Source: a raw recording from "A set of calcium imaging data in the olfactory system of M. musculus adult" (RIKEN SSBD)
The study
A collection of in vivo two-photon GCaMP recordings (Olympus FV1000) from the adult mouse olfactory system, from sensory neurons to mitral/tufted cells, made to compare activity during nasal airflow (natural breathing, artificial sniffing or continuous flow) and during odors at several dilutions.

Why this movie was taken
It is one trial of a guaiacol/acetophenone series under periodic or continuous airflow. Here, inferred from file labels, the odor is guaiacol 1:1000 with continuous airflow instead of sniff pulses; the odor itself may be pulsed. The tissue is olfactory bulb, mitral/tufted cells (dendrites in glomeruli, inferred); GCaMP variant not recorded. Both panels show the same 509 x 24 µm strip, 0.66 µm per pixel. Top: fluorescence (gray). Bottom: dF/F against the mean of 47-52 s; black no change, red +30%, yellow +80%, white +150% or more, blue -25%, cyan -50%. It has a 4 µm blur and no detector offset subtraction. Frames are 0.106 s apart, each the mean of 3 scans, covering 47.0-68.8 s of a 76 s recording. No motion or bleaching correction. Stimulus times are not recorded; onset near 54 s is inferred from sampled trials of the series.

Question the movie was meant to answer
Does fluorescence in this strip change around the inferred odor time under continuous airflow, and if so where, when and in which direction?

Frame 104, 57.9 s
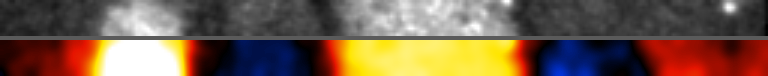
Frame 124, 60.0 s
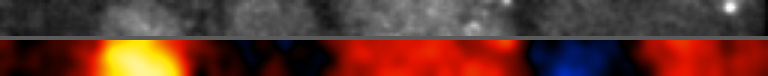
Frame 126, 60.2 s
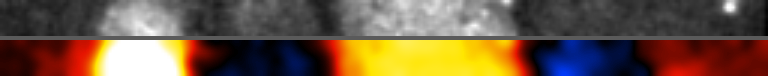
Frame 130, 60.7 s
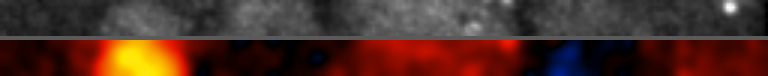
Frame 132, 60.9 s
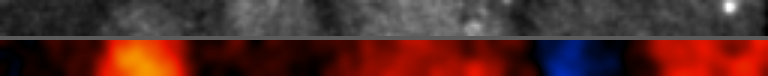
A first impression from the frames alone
A third site rises slowly during odor and peaks after both fast responders have emptied. Frames: this tissue climbs irregularly from about 56 s, reaches 30-40% at about 61.6-64 s when the bursts have ended, then fades to about 15% with large swings. It does not show the sharp 0.6 s bursts of the two fast responders. The change stops at the third territory's border, and the compact spot stays in place. The notes say a repeat trial shows the same slow course. Inference: this could be slow odor input to a less sensitive glomerulus, an off-response or release from inhibition, residual odor, or slow neuromodulation. The odd feature is that its maximum falls outside the strong drive. Its pre-odor swings and the single focal plane limit certainty.

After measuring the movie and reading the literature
One smell patch stays active after the odor
In two of two guaiacol trials, one patch of a mouse's smell center brightened during the odor pulses and stayed raised for about 8 seconds after them, whereas in four of four trials with another, more concentrated odor it followed each pulse and dropped back within about half a second.

What cannot be tested comes first: there are no blank trials, no other guaiacol dose or duration, no sensory-axon or calcium-independent channel and no valve signal. Cause is therefore untested.

Each glomerulus of the olfactory bulb pools input from one receptor type, and its mitral and tufted cell dendrites usually follow odor pulses. In this guaiacol trial two territories respond strongly. A third, dim territory around a fixed bright spot behaves differently.

In movie 69 it climbs to +22% late in the odor, reaches +36% at 61.6-64 s after a last burst at 60.46 s, and is still +15% at the end of the clip. The repeat, movie 70, peaks at 61.5 s and ends at the same level. So an elevation outlasting odor is present in 2 of 2 guaiacol trials. The rest of the first reader's claim is weaker. The post-odor increase is clear in 69 (+0.112, 0.076 to 0.149) but not in 70 (+0.075, -0.011 to 0.144), where it shrinks to 0.020 with a 5-s window. The rise is clearly slow in one trial of two. The fast responders have not both emptied: T1 is still decaying at the peak in 70, and T3 is still raised in 69. The swings are the site's usual spontaneous activity.

Focus, drift, baseline choice and blur do not explain it; a structural channel would be needed to close that question.

The best control is the other odor. In 4 of 4 acetophenone trials the same territory locks to the pulses (R2 0.84-0.92) and falls to the pre-odor range by about 60.8-61.1 s. Under guaiacol no locking is detected (R2 0.09-0.10). Injected modulation of 0.08 would have been found always in 69 but in 71% of phases in 70, so weak locking remains possible. The comparison is confounded: guaiacol is more dilute by label, and both guaiacol trials follow the acetophenone trials by file number.

Weak drive slowly integrated in the circuit is my leading explanation (0.35, inferred). Lingering guaiacol is close behind (0.3). Relief from inhibition alone is unlikely: recovery of the suppressed neighbor T4 does not track this site (0.25 and -0.26), and the site is already raised during odor.

The record has no paper, and the likely source was not found, so whether it plots this trace is unknown. Slow rise, slow decay and occasional off-responses of mitral cells are already described (PMC4219419), as are post-odor glomeruli at low dose (PMC6768483). What is left is a modest new case: one territory, two odors, two time courses, in six trials of what appears to be one field.

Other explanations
1. Lingering guaiacol at a sensitive or slowly unbinding receptor (about 0.3). For: outlasts odor by about 8 s; guaiacol only. Against: T1 and T3, the strongest guaiacol responders, are at or below baseline by 64-66 s, but unequal sensitivity could explain that. It also does not easily explain a further rise after the last pulse in 69.
2. Pure off-response or rebound, or release from inhibition alone (about 0.15). For: post-odor step in 69. Against: already +18-27% during the odor in both trials from 56 s; acetophenone leaves the site slightly below baseline (-0.04 to -0.06 in the first 3 s, 4 of 4).
3. Slow neuromodulation, state change or session order (about 0.12). By file number, both guaiacol trials come after all four acetophenone trials, so odor and order are confounded. Against: rise follows odor onset in 2 of 2, sharp border, flat neighbor.
4. Motion, focus, blood or bleaching artefact, or a chance fluctuation (about 0.05). Against: spot contrast and T4 flat; peak of about six pre-odor SDs; repeat. Not excluded: no structural channel, and the spot partly saturates in the display.
Remainder about 0.03: other.

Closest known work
Nearest: PMC4219419 (opened). Mouse bulb, two-photon: mitral cells and glomerular-layer interneurons show slow rise and slow decay, about 25% peak within 3 s of a 15-s odor, and mitral cells occasionally show off-responses; tufted cells are fast. Same: slow, delayed responses beside fast ones to one odor. Differs: cell bodies, longer odor. Left as new here: only that one territory is pulse-following for one odor and smooth and outlasting for another, in one field.
PMC6768483 (opened): some ventral-lateral glomeruli respond after odor removal, mainly at 0.1% odor, in part from vacuum pressure change. Same: post-odor response at the weaker dose. Differs: sensory axons, lateral bulb, a response to removal.
PMC3578271 (opened): OFF juxtaglomerular neurons, tied to offset by varying duration. Differs: transient, single cells.
PMC6597857 (opened in passages): mitral/tufted responses later and more varied than sensory input, single-sniff scale.
PMC8127944, PMC11908152, PMC5719977 (opened in passages): no match in passages seen.
PMC4585128 (not opened, abstract only): glomerular habituation after long odor.

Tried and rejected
Bleed from T4: T4 flat or negative, pre-odor correlation -0.09 and 0.06. Focus: spot's brightest pixels correlate 0.75 and 0.59 with S5, but include surrounding tissue and saturated pixels; background-subtracted ring flat. Release tracked by T4: inconsistent sign. First color decoding was biased, replaced by a fitted scale. Pre-odor block-difference null (-0.022 to 0.007 in the guaiacol trials) is nearly one independent block per trial and carries little weight.
Could processing have made it? Averaging 3 scans (0.106 s) leaves 1.67 Hz resolvable, as acetophenone shows; the 4 µm blur cannot carry signal over 30 µm or more of flat T4. The 47-52 s baseline is stable. Missing detector-offset subtraction makes color percentages too small and the unknown gray black point makes gray percentages too large, so amplitude is uncertain but timing is not. The excerpt ends at 68.8 of 76 s, so full recovery is not seen.

